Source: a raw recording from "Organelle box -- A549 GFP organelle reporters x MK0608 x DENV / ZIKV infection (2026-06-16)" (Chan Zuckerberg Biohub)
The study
Live A549 human lung adenocarcinoma cells carry one GFP organelle marker and one mCherry virus reporter. Wells combine the antiviral MK-0608 (blocks viral genome replication) or its solvent DMSO with no infection, dengue or Zika virus. Imaging is spinning-disk confocal, every 6 h.

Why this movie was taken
It is one of 9 fields of well A6, uninfected with DMSO, the vehicle control for the MK-0608 and Zika wells. Top left: GFP-tagged G3BP1, a stress granule marker, as a maximum projection that may not span the cells' whole depth. Top right: label-free phase, one plane. Bottom left: mCherry pAL17, a Zika translocation sensor; from general knowledge, not the record, such sensors are anchored in the endoplasmic reticulum and enter the nucleus once cut by viral protease. Bottom right: merge, GFP green, mCherry magenta. Four frames, at 0, 6, 12 and 18 h after the first; 0.353 µm per pixel. Fluorescence has gamma 0.7 and fixed contrast, and bright parts can saturate. Bleaching, drift and focus are uncorrected. Cells can move, divide or detach unseen between frames; fields may overlap.

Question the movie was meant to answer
Without virus or drug, how are G3BP1 and the sensor distributed in the cells, and does this, or the cells themselves, change over 18 h?

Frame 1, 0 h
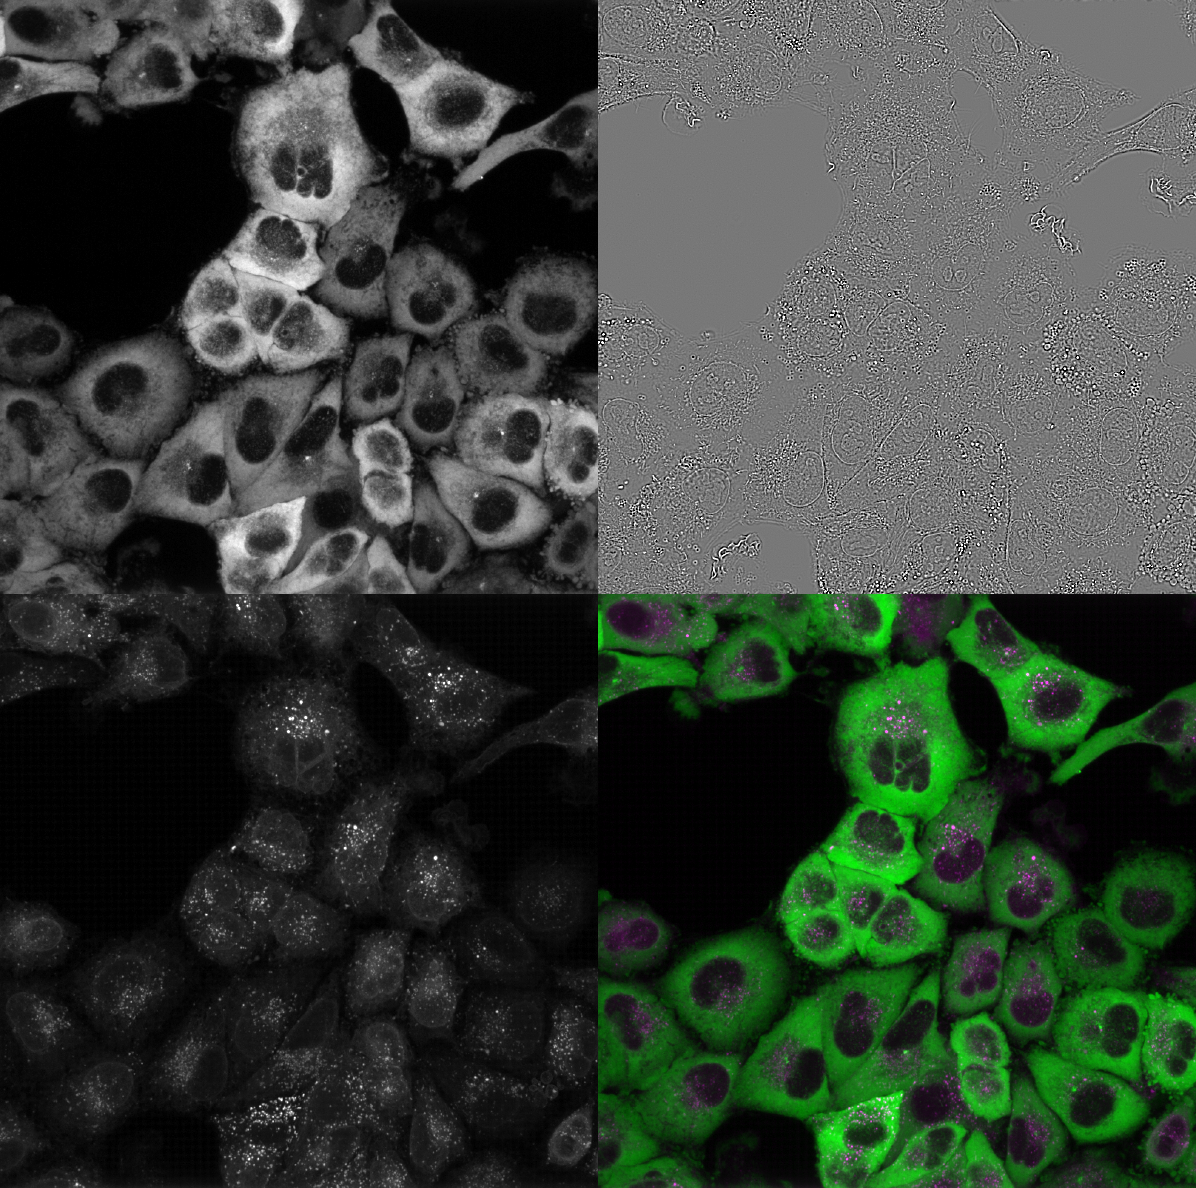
These A549 lung adenocarcinoma cells carry two reporters that ask whether a cell is stressed or infected. G3BP1 is an RNA-binding protein that is normally dispersed in the cytoplasm; when translation initiation stalls, it condenses with untranslated mRNA into stress granules. The Zika sensor is thought to stay anchored in the ER until viral protease cuts it and its mCherry part moves into the nucleus. With neither virus nor MK-0608, this well tests how stable both readouts are over 18 h in vehicle alone.

The cells now look largely unstressed: G3BP1 fills the cytoplasm smoothly and leaves the nuclei dark, with only isolated bright specks in a few cells, too sparse for a typical stress granule response. Its level differs severalfold between neighbours, probably reflecting uneven transgene expression. The sensor forms a faint cytoplasmic haze and thin rims around nuclei, as expected for a protein in the ER, whose membrane continues into the nuclear envelope. It also forms bright puncta clustered beside nuclei, where lysosomes or Golgi often gather; these could be sensor undergoing turnover, though no marker identifies them. Nuclear interiors are on average no brighter than the surrounding cytoplasm, so cleavage is not evident.

The cells spread in patches around open substrate, which is about a quarter of the field. One large cell holds a multilobed nucleus or several abutting nuclei, with sensor-lined envelope running between the lobes, perhaps after a failed division. Elsewhere two compact, G3BP1-rich cells lie pressed together with a cleft between them, possibly recent daughters.

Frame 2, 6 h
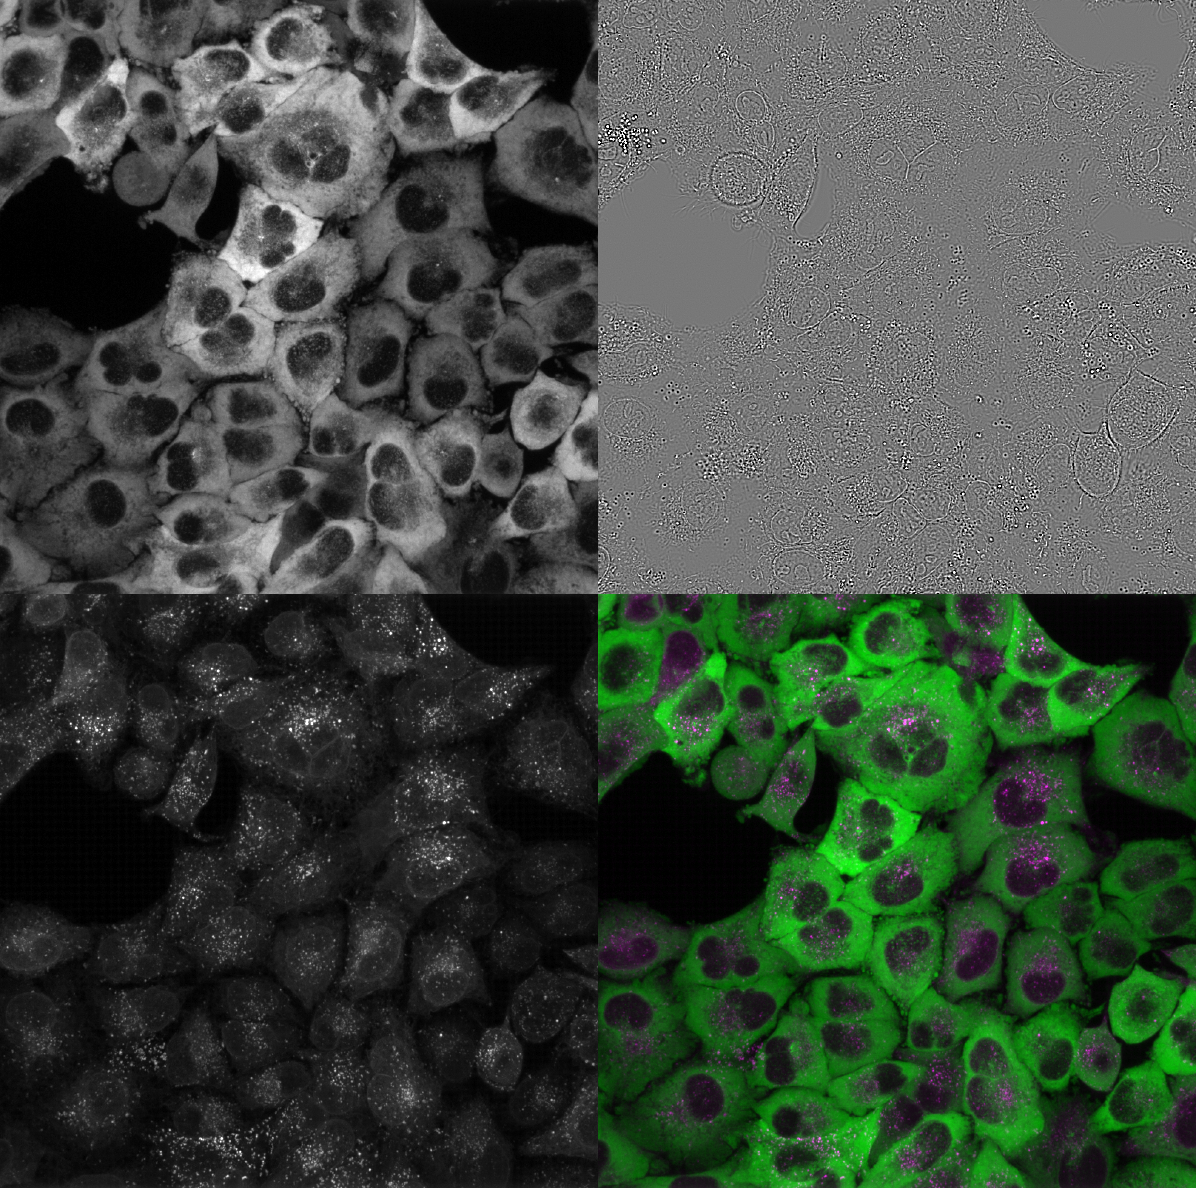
The monolayer is closing over open substrate, which has fallen from about 26% to 10% of the field. Cells have moved into the space beside the large multinucleated or lobed cell. That cell has changed shape without clearly growing in area (about 2,000 µm² both times), and its lobes and their envelopes are intact, which argues against apoptotic fragmentation and fits a viable polyploid cell. Roughly 65 cells now occupy the field, up from about 45. A549 cells typically divide about once a day, so this rise probably needs migration into the field as well as division. Proliferation has one likely trace: where one cell very low in G3BP1 lay, two similar cells now lie side by side.

Division may also be failing. In place of the compact, cleft pair seen at 0 h there is one broad cell with two abutting nuclei and shared cytoplasm; if it is the same pair, cytokinesis regressed or the cells fused. At the gap's edge, one cell has rounded into a 19 µm sphere with fine fibres to the substrate, and G3BP1 fills it without a dark nucleus. This suggests mitosis, when nuclear envelope breakdown lets cytoplasmic protein mix throughout, though no chromosome marker excludes a detaching cell.

G3BP1 stays diffuse, so this growth and movement come without a stress granule response. The sensor still forms juxtanuclear puncta and nuclear rims, with no clear nuclear gain. Nuclei that stand out in the merge mostly belong to cells with little G3BP1, so weak sensor signal is simply less masked there.

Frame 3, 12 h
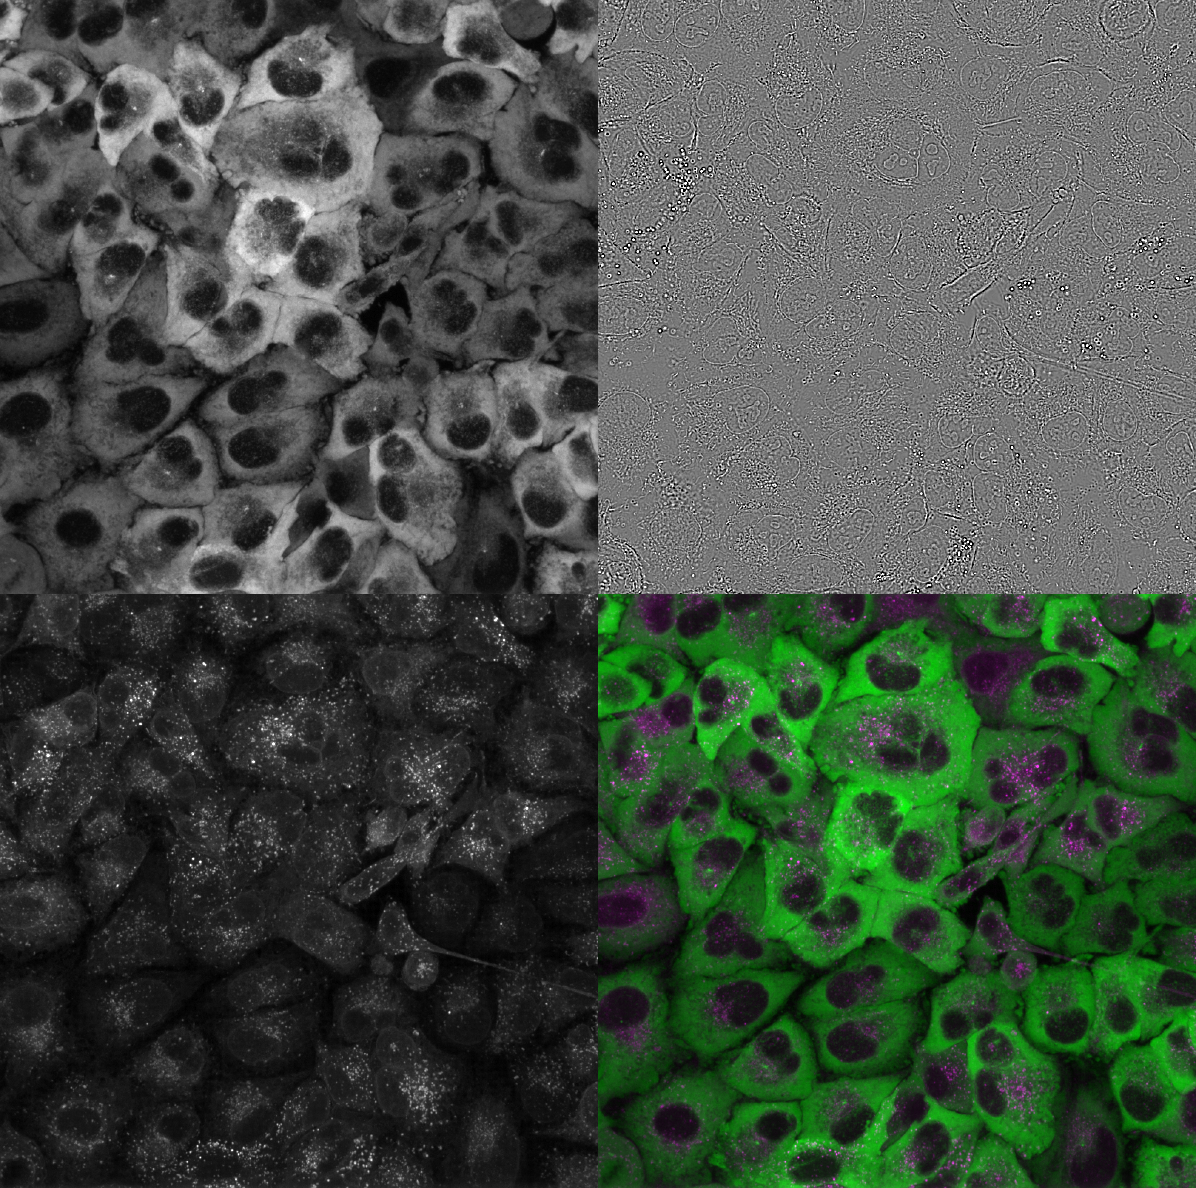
The cells have almost closed the monolayer: both large gaps seen at 6 h are now covered, leaving only a sliver of bare substrate, well under 1% of the field. About 75 cells now share the field, up from about 65, so cell number rose about as fast as covered area. The average cell has therefore not spread further; more cells, arriving by migration or division, did most of the closing, though divisions cannot be traced across 6 h. Crowding now shapes the cells. The large polyploid cell is hemmed in and narrowed between neighbours, losing perhaps a tenth of its area, with its lobes intact and sensor puncta gathered on one side. The rounded cell at the old gap is gone; whether it divided, respread or detached is unresolved. A new sphere filled with G3BP1 has appeared near the field's edge, possibly another mitosis. The cell that replaced the cleft pair remains binucleate in one spread cytoplasm, so that state has lasted at least 6 h.

Beside the remaining gap, narrow cells low in G3BP1 but rich in sensor squeeze between neighbours, and one extends a thin process at least 60 µm long, perhaps a retraction fibre. Small round bodies beside it could be rounded cells or debris from a dying one.

G3BP1 remains diffuse with only sparse specks, so crowding has not triggered stress granules. Sensor puncta persist without a general shift into nuclei. Lobed nuclei occur in several cells, so the large cell is not unique.

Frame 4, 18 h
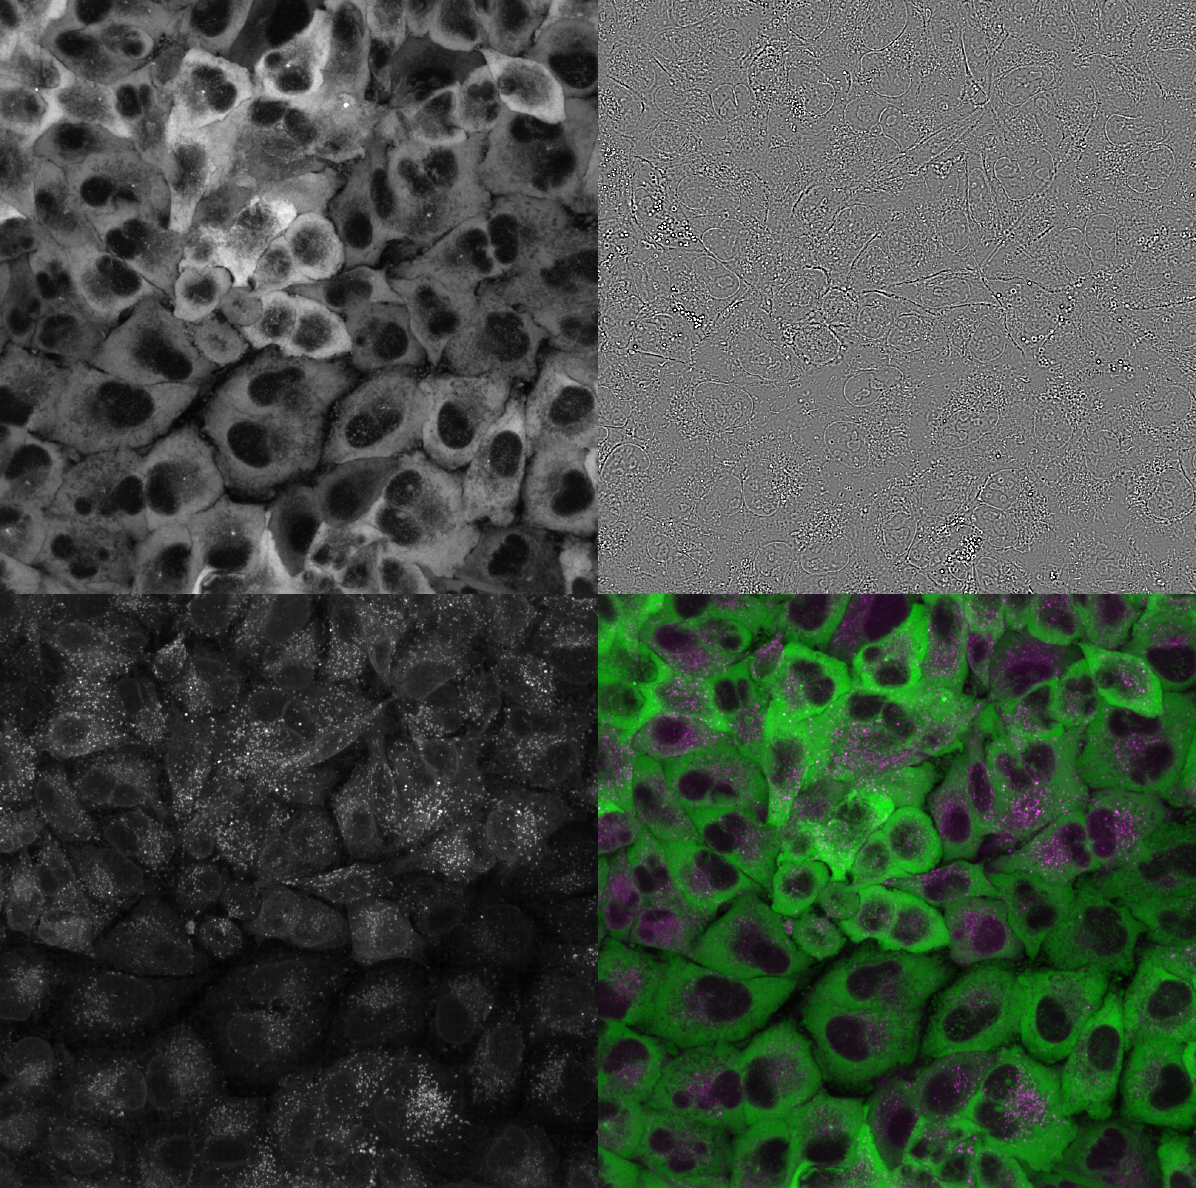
The monolayer is now essentially closed, and the cells keep packing together, with about 85 in the field against about 75 at 12 h. The last sliver of substrate is covered. G3BP1-rich cells form a tight cluster near the centre, including small neighbours lying in pairs, which may be recent daughters, although no division was captured. Pale round bodies beside them could be rounded cells or debris. The large polyploid cell is probably still present, but neighbours overlap it and its outline is hard to follow.

Below this cluster, the boundary that separated two nuclei at 12 h is now faint and traceable only part of the way between them. Regression of an incomplete cytokinesis could do this, but a tilted or overlapped boundary is as likely. The binucleate cell that replaced the cleft pair keeps both nuclei, with the field's densest sensor puncta beside them. Near the lower edge, another cell holds at least three unequal nuclear voids, each rimmed by sensor, so they are probably nuclei or micronuclei rather than vacuoles.

Despite crowding, G3BP1 remains diffuse with rare specks, and nuclear sensor still only matches the surrounding cytoplasm. Sensor signal within cells has, however, risen by about a third since 0 h while G3BP1 has not. Bleaching would lower it, so sensor may be accumulating, though focus or crowding could contribute. In this field both reporters therefore keep a stable distribution as the cells reorganise, but the sensor's brightness drifts upward.

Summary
G3BP1 is a cytoplasmic RNA-binding protein that gathers into stress granules when translation initiation stalls. The Zika sensor should stay in the ER unless viral protease cuts it and frees mCherry to enter the nucleus. Neither response appeared in these uninfected, vehicle-treated cells. At 0 h they formed patches around open substrate, with smooth cytoplasmic G3BP1, dark nuclei, and sensor in a faint haze, nuclear rims and juxtanuclear puncta. Bare substrate fell from about 26% of the field to 10% at 6 h, a sliver at 12 h and none at 18 h. Cell number rose from about 45 to about 85 by eye, so the average cell's footprint shrank: more cells, through migration and division, closed the sheet rather than wider spreading. No division was caught in progress, but G3BP1-filled spheres at 6 and 12 h were probably mitotic. A large cell with a lobed nucleus stayed attached through 12 h, then became hard to follow as neighbours overlapped it.

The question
G3BP1 was diffuse in the cytoplasm and largely excluded from nuclei, with levels varying severalfold between cells and only rare specks. Sensor inside nuclei stayed about level with the surrounding cytoplasm in every frame. Both readouts can respond: in two Zika-infected vehicle fields, typical nuclear sensor rose to about twice the surrounding level by 18 h and G3BP1 granules became many times more frequent. Here neither distribution shifted, though sensor brightness within cells rose by about a third while G3BP1 did not; two other uninfected fields, one with MK-0608, showed a similar rise. The cells did change, becoming more numerous, crowded and confluent. The answer on reporters is clear for distribution at the sampled times and partial otherwise: six-hour gaps could hide transient granules, focus and crowding limit intensity comparisons, and no nuclear marker excludes weak cleavage. Vehicle effects cannot be tested without untreated cells.

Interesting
Two compact cells separated by a cleft at 0 h were replaced by 6 h by one broad cell with two abutting nuclei, which stayed binucleate to 18 h. Cytokinesis regression or cell fusion could produce this and feed the lobed and multinucleate population. Confidence is moderate, since identity across the first 6 h is inferred from position and G3BP1 level. A second pair lost part of its boundary at 18 h, less convincingly. Imaging every 10 minutes with membrane and chromatin markers would test this.

The sensor forms bright juxtanuclear puncta without virus, and their abundance differs between cells. They may be lysosomes, where mCherry fluorescence persists [PMC3931630], or aggregates of overexpressed sensor. The puncta are certain, but their identity is a guess. LAMP1 and ER co-labelling, plus bafilomycin and blots for free mCherry, would test it.

Small round bodies lay beside crowded cells at 12 and 18 h, some with clear sensor signal but little G3BP1. They may be dying cells or fragments squeezed out by crowding. Confidence is low, and continuity between frames is unproven. Z-stacks with a caspase reporter, at different seeding densities, would help.

